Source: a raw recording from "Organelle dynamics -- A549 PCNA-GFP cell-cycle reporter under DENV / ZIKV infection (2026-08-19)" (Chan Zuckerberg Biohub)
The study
Live A549 human lung adenocarcinoma cells, endogenously tagged with PCNA-GFP, were left uninfected (well B2) or infected with Dengue (B3) or Zika virus (B4) at MOI 5, and imaged on the mantis correlative label-free and light-sheet microscope. Seeding was 70,000 cells per well; 25 fields were filmed per condition.

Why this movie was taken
It is one field of the uninfected control, for comparison with the infected wells; it was not chosen for what it shows and may be uneventful. Left panel: fluorescence, white = PCNA, a reporter of DNA replication foci and so of S phase. Right panel: label-free phase of the same field, one plane. 67 frames, 30 min apart, from 5 h to 38 h after the other wells were infected; 0.227 µm per pixel. Fluorescence is a projection that may not span the cells' whole depth, reduced in size and shown at gamma 0.55 with fixed contrast; the brightest parts can saturate. Bleaching, drift and focus are uncorrected. No channel reports infection, and the virtual-stain channels are not shown. Fields of one well can overlap, so they are not independent replicates.

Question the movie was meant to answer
How do the PCNA signal, the nuclei and the cells' shape and number behave over time without virus?

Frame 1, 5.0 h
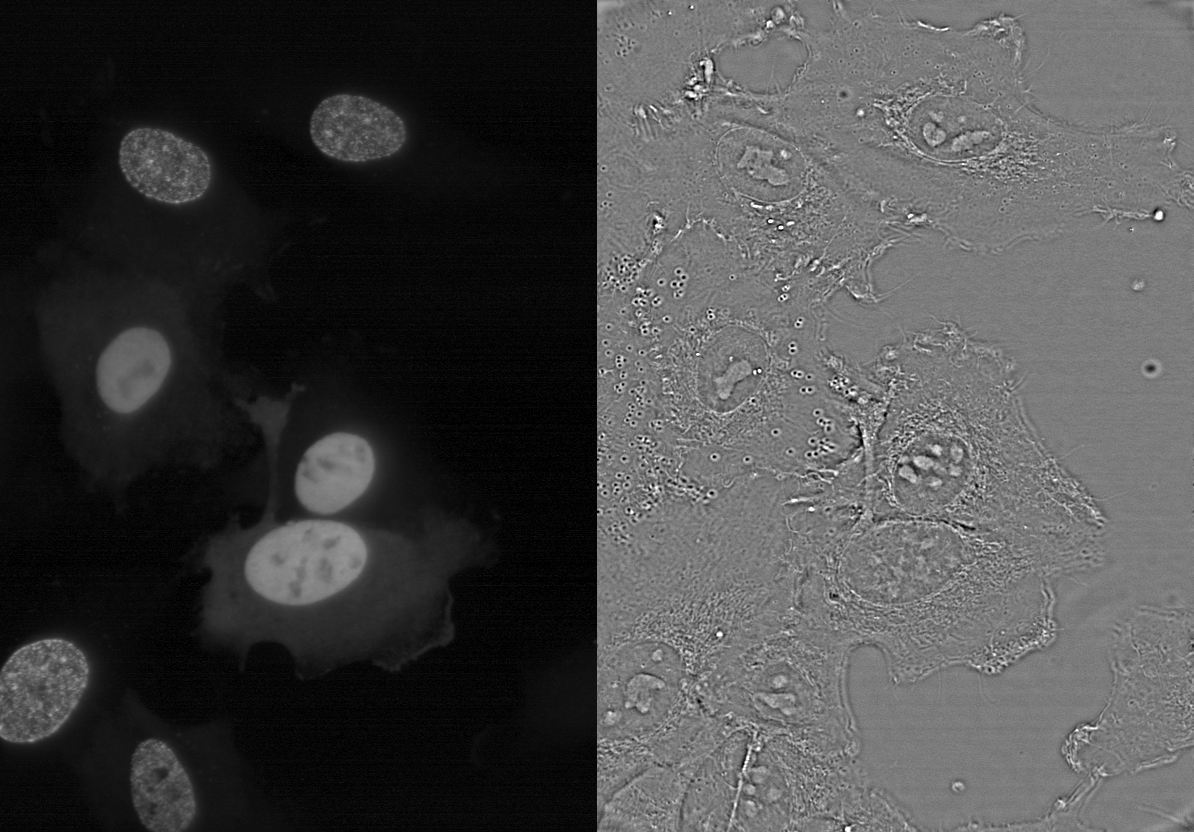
These are A549 lung adenocarcinoma cells, spread as a flat, incomplete epithelial sheet with bare substrate still to grow into. PCNA is the ring-shaped clamp that holds DNA polymerases on the template. In S phase it gathers at replication sites as foci, while in G1 and G2 it is diffuse in the nucleus and largely kept out of nucleoli. The tagged protein therefore reports each cell's passage through the cycle, and this uninfected well shows how that passage, cell shape and cell number run without virus.

The population is asynchronous. Four nuclei, two in the upper cells and two at the lower left, are replicating DNA: their PCNA is broken into many fine foci spread through the nucleus, a pattern typical of early to mid S phase in other cells. Three others hold smooth PCNA with dark nucleolar gaps, so they are outside S phase. The largest and brightest of these is probably in G2, and the small, dimmer one may be in G1, but a single frame cannot settle either. One lower-left cell has a clear nucleus and nucleoli in phase but little visible PCNA, perhaps because it expresses little or is untagged. No cell is rounded for mitosis, and ruffled margins facing open substrate suggest active spreading.

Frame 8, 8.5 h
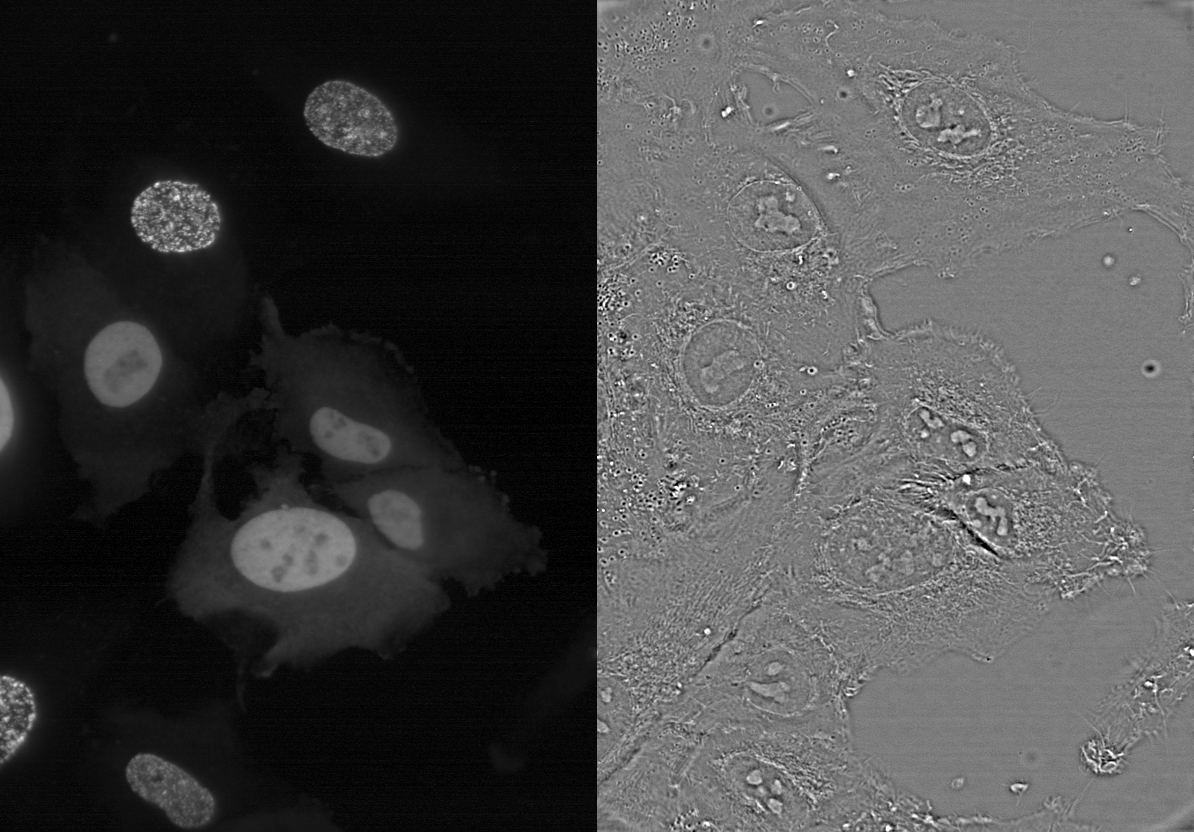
The central cell just above the largest nucleus was in late G2 at 5.0 h and has now divided, a normal mitosis in this uninfected well. By 5.5 h its nuclear envelope had broken down: PCNA filled the whole contracted cell, which stayed anchored by retraction fibres. At 6.0 h it was pinched at the equator, consistent with a cytokinetic furrow. By 6.5 h two small nuclei had reformed and were re-importing PCNA. The daughters' blebbing margins then flattened onto the open substrate, and their smooth PCNA with nucleolar gaps fits early G1. Each nucleus is dimmer than the mother's, probably because the PCNA pool was shared between them and some remains cytoplasmic. At the lower edge a cell rounds by 6.0 h, blebs and respreads by 7.5 h, probably a second mitosis mostly out of view.

The left of the two upper replicating cells and the one at the lower-left edge have advanced through S phase, their fine foci becoming brighter and coarser, probably as replication moves to later-firing domains. The other two remain finely speckled. The largest nucleus has not divided, so its G2 assignment remains untested.

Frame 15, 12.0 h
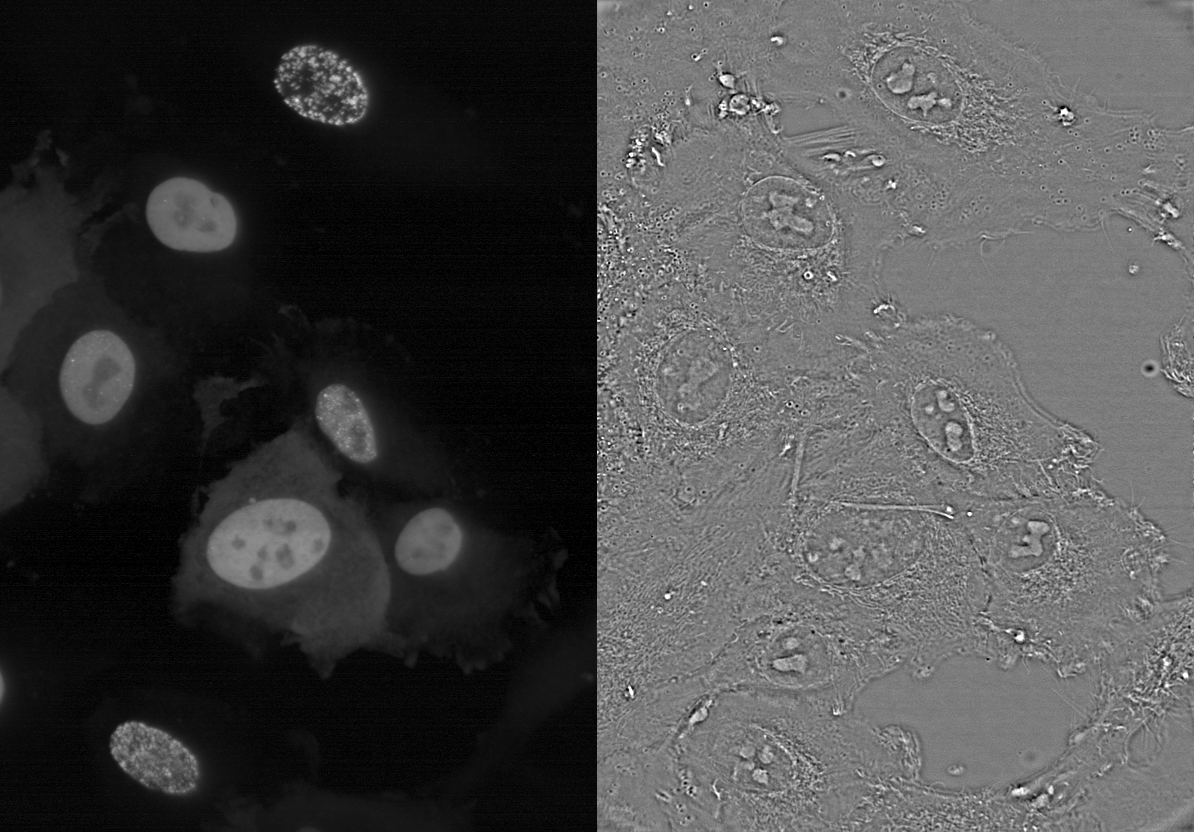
The cell cycle turns over in both directions here. The left of the two upper replicating cells finishes S phase. Its foci merge into fewer, brighter clusters by 10.0 h, probably late-replicating heterochromatin, then by 11.0 h its PCNA is diffuse with only a few residual specks. By 12.0 h these too have almost gone, so it has entered G2. Its upper-right neighbour now shows similar coarsening, while the lower-left cell remains finely speckled and is still replicating.

The upper daughter of the earlier division begins S phase: its PCNA stays smooth through 11.5 h, then gathers into foci by 12.0 h, about 5.5 h after its nucleus reformed. Its sister is still smooth, so the two differ at least slightly in G1 length. Faint new specks in the left-middle nucleus may mark another S-phase entry.

At the left edge, a cell probably divided around 9.0 h, leaving two PCNA-containing cytoplasmic areas, though its nuclei lie out of view. The largest nucleus has neither divided nor formed foci after 7 h, weakening a simple G2 assignment; a long G2 or G1 remains possible.

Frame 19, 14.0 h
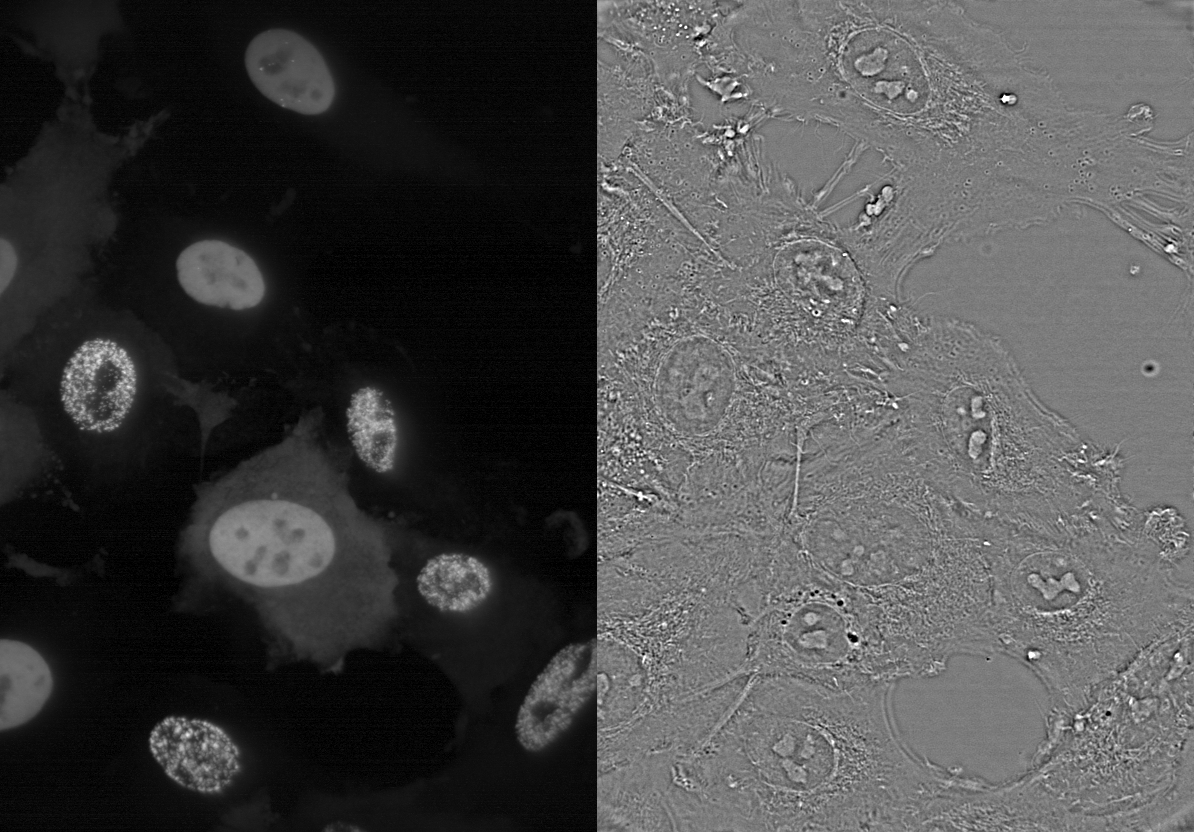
S-phase entry and exit occur side by side. The left-middle cell's faint specks were indeed the start of replication: foci fill the nucleus by 12.5 h and brighten sharply by 13.0 h as the surrounding haze dims, consistent with diffuse PCNA being loaded onto forks as many origins fire. The lower daughter also starts, with first foci at 12.5 h and a full pattern by 13.0 h. The sisters' G1 lengths therefore differ by only about half an hour, perhaps reflecting a shared inheritance of cycle regulators.

The upper-right cell ends S phase. Its foci thin out to a few specks by 13.0 h, and its PCNA is almost entirely diffuse by 14.0 h, so it is entering G2. The lower-left cell is still replicating after at least 9 h, with coarsening foci. The largest nucleus remains smooth.

No mitosis is visible. Of the nuclei appearing at the edges, the upper left one lies in cytoplasm left by the 9.0 h division and is probably that daughter's. The smooth one below it lies where a replicating nucleus left view by 10.0 h; it is probably the same cell after S phase. The lower cell-free gap narrows and becomes rounder as the bordering cells spread or contract around it.

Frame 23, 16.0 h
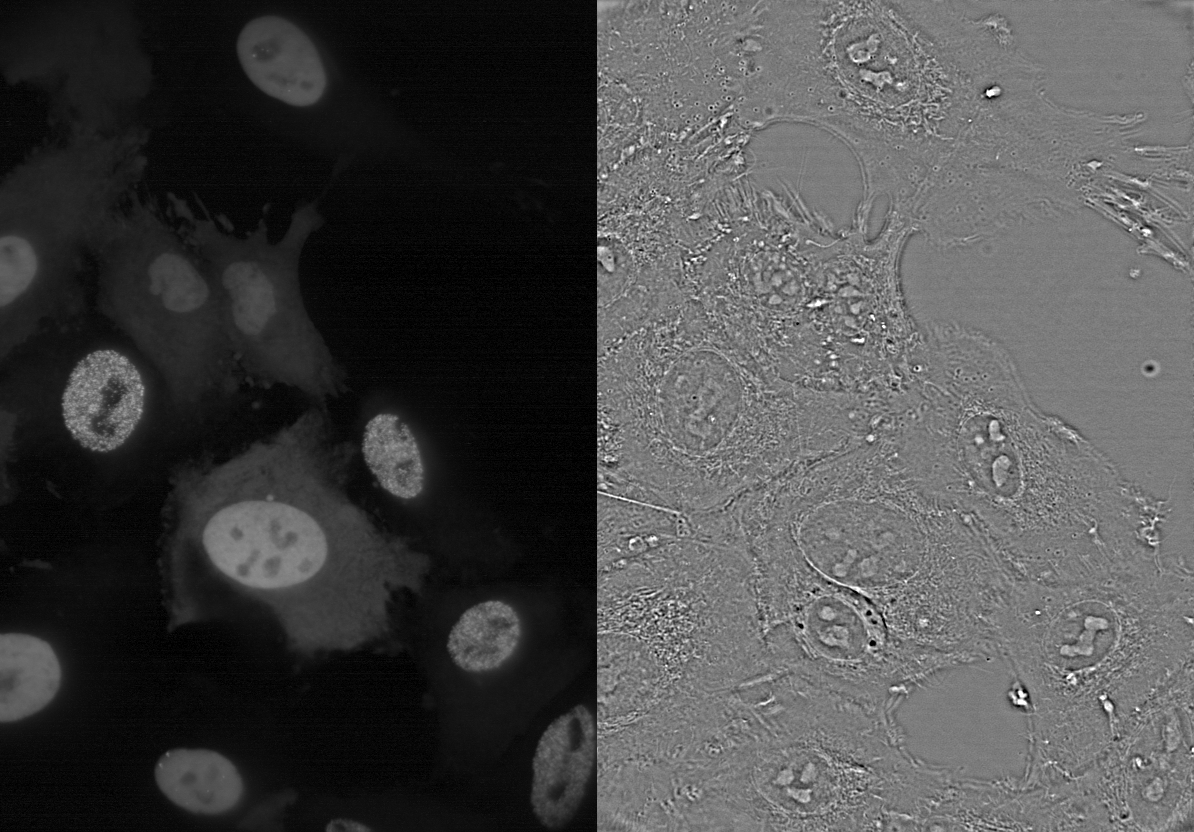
The left of the two upper cells, which had finished S phase by about 11 to 12 h, now divides, giving a G2 of roughly 3 h. At 14.5 h its nucleoli lose definition in phase while PCNA is still nuclear, which fits prophase nucleolar disassembly. By 15.0 h the cell is rounded on retraction fibres and PCNA fills it, so the envelope has opened. By 15.5 h two blebbing daughters have reformed dim nuclei, and by 16.0 h they have flattened and are re-importing PCNA, though much remains cytoplasmic.

The lower-left cell ends S phase: its foci condense into a few bright clusters by 15.5 h, then PCNA is almost uniformly diffuse at 16.0 h. It was already replicating at 5.0 h, so its S phase lasted at least 10.5 h.

In the left-middle cell and the older sister pair, foci become finer and more even as nuclei enlarge, probably early S progression. The largest nucleus is still smooth after 11 h, so prolonged arrest is possible. The lower gap keeps closing.

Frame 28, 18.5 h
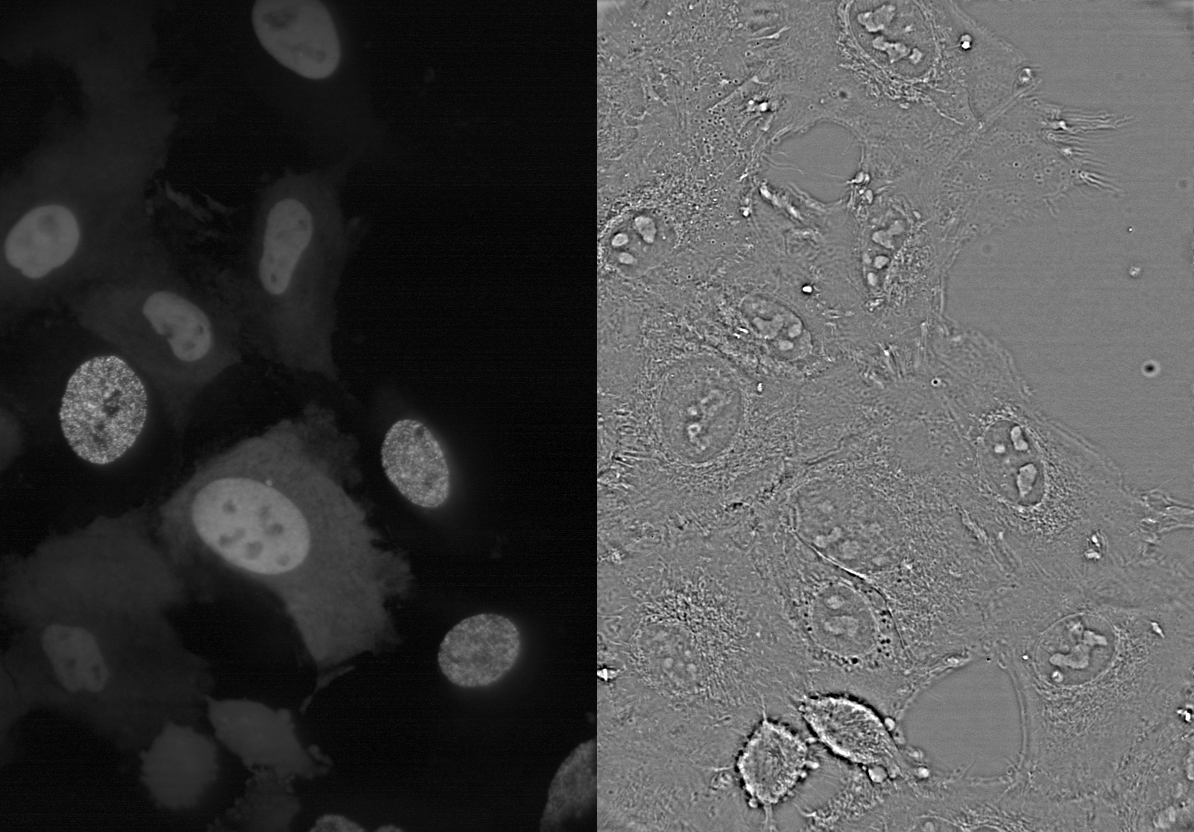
Two more cells divide in this well. At the left edge, a cell with smooth nuclear PCNA at 16.0 h has contracted onto retraction fibres by 16.5 h, with PCNA throughout its cytoplasm as the envelope opens. By 17.5 h one spread daughter holds a dim reformed nucleus; its sister is probably out of view. The lower-left cell that had just left S phase follows: its nucleoli fade by 17.5 h, it is round and filled with PCNA at 18.0 h, and two blebbing daughters, without distinct nuclei yet, are separating at 18.5 h. Its G2 was therefore about 2 h.

The upper daughters from 15.5 h move apart, and their nuclei grow brighter relative to the cytoplasm as PCNA import continues in G1. The left-middle cell and the older sisters are still replicating.

The largest nucleus remains smooth after 13.5 h, far longer than either G2 timed here. A persistent PCNA spot at its rim could be a micronucleus, a possible sign of earlier missegregation and arrest.

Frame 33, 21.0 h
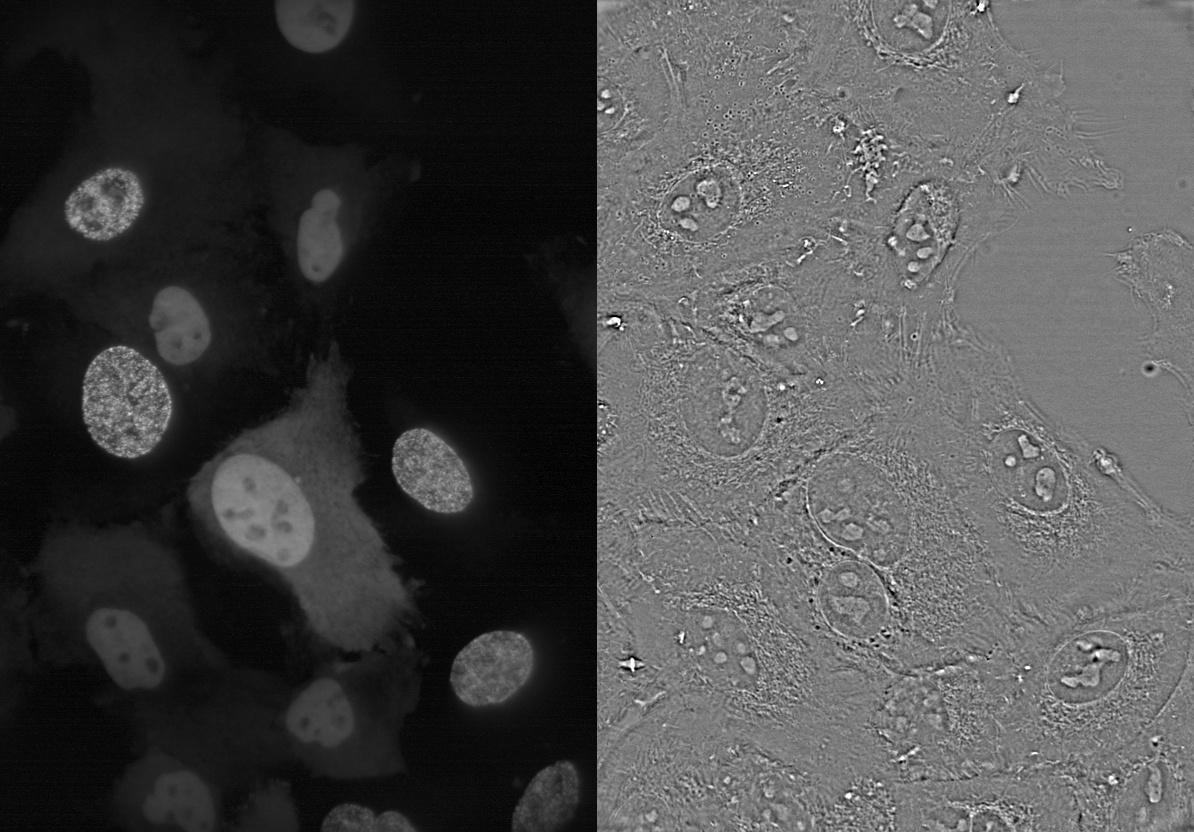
The two daughters of the lower-left division enter G1, and another cell starts replicating. Both daughters have dim reformed nuclei by 19.0 h while their surfaces still bleb strongly. By 19.5 h their PCNA outlines nucleoli, and by 21.0 h they have flattened. Their spreading probably helps close the lower gap, a sliver at 20.5 h and gone by 21.0 h. The upper gap has also sealed, so the sheet becomes more continuous.

The upper-left cell's PCNA is smooth at 19.5 h, gathers into foci at 20.0 h and brightens at 20.5 h, repeating the rapid loading seen in the left-middle cell. That cell is still replicating after 8.5 h; its foci look coarser and now trace the nuclear rim, probably mid S. The older sisters also continue. The upper-right cell, now at the top edge, is still smooth about 7.5 h after S phase, more than twice the G2 phases timed so far.

The 15.5 h daughters remain smooth after 5.5 h, an age at which the first older sister was already replicating. One nucleus has become constricted into a small lobe, perhaps from mechanical squeezing. The largest nucleus stays smooth after 16 h, yet its cell extends a protrusion, so it remains motile without cycling.

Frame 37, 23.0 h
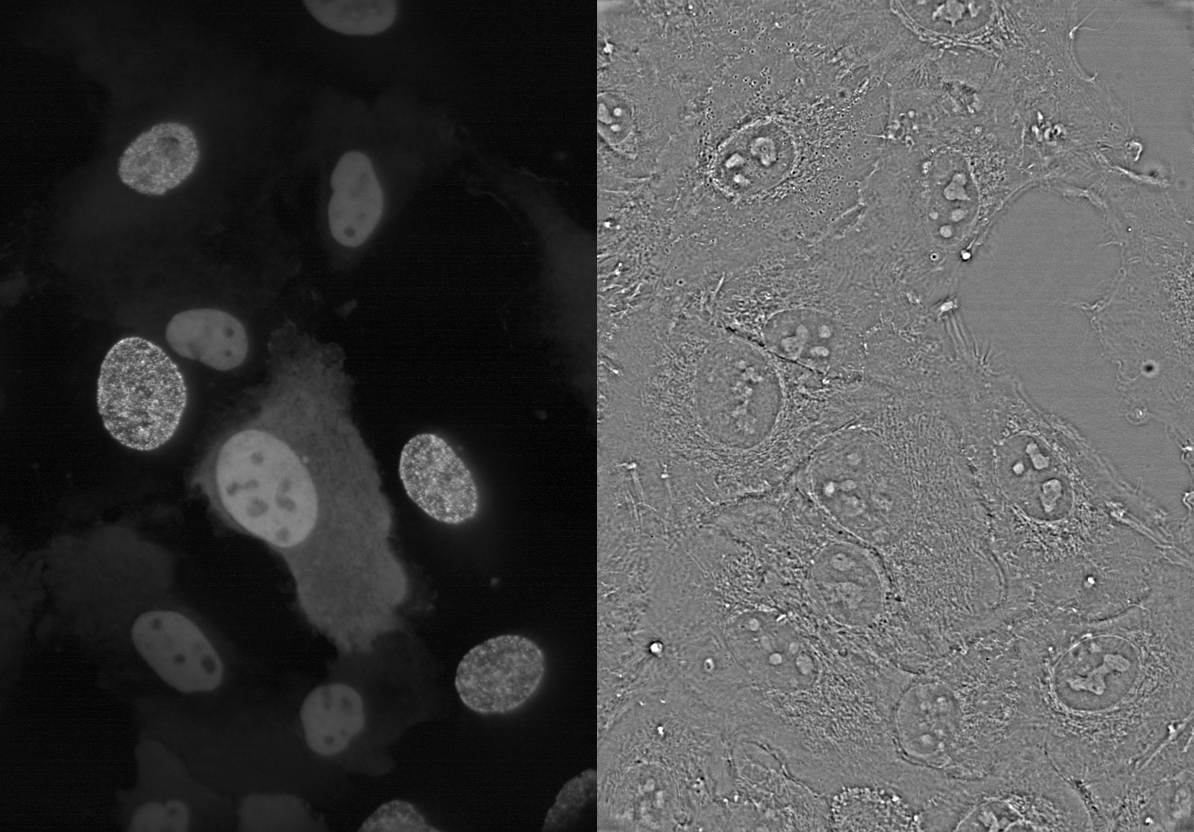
No cell divides over these two hours, as ongoing S phases advance and G1 cells regrow. The upper-left cell, 3 h into replication, repeats the earlier pattern of early S: its initially coarse PCNA foci become finer and more even. The left-middle cell keeps foci along its nuclear rim and gains a few brighter ones, and the older sister nearest the gap coarsens, consistent with mid-S progression. All three of these longer-running S phases, including the other sister's, have now lasted 10.5 to 11 h.

The 15.5 h daughters stay smooth after 7.5 h, so G1 length varies clearly between families. The constricted nucleus rounds out to a slight notch as its cell flattens; this reversibility supports transient squeezing. The lower-left daughters also remain smooth, with nuclei more distinct from cytoplasm, probably still in G1.

The largest nucleus is unchanged after 18 h, while its cell's narrow protrusion broadens into a ruffled front. Cells approaching from the right turn the open margin into a shrinking, rounded gap.

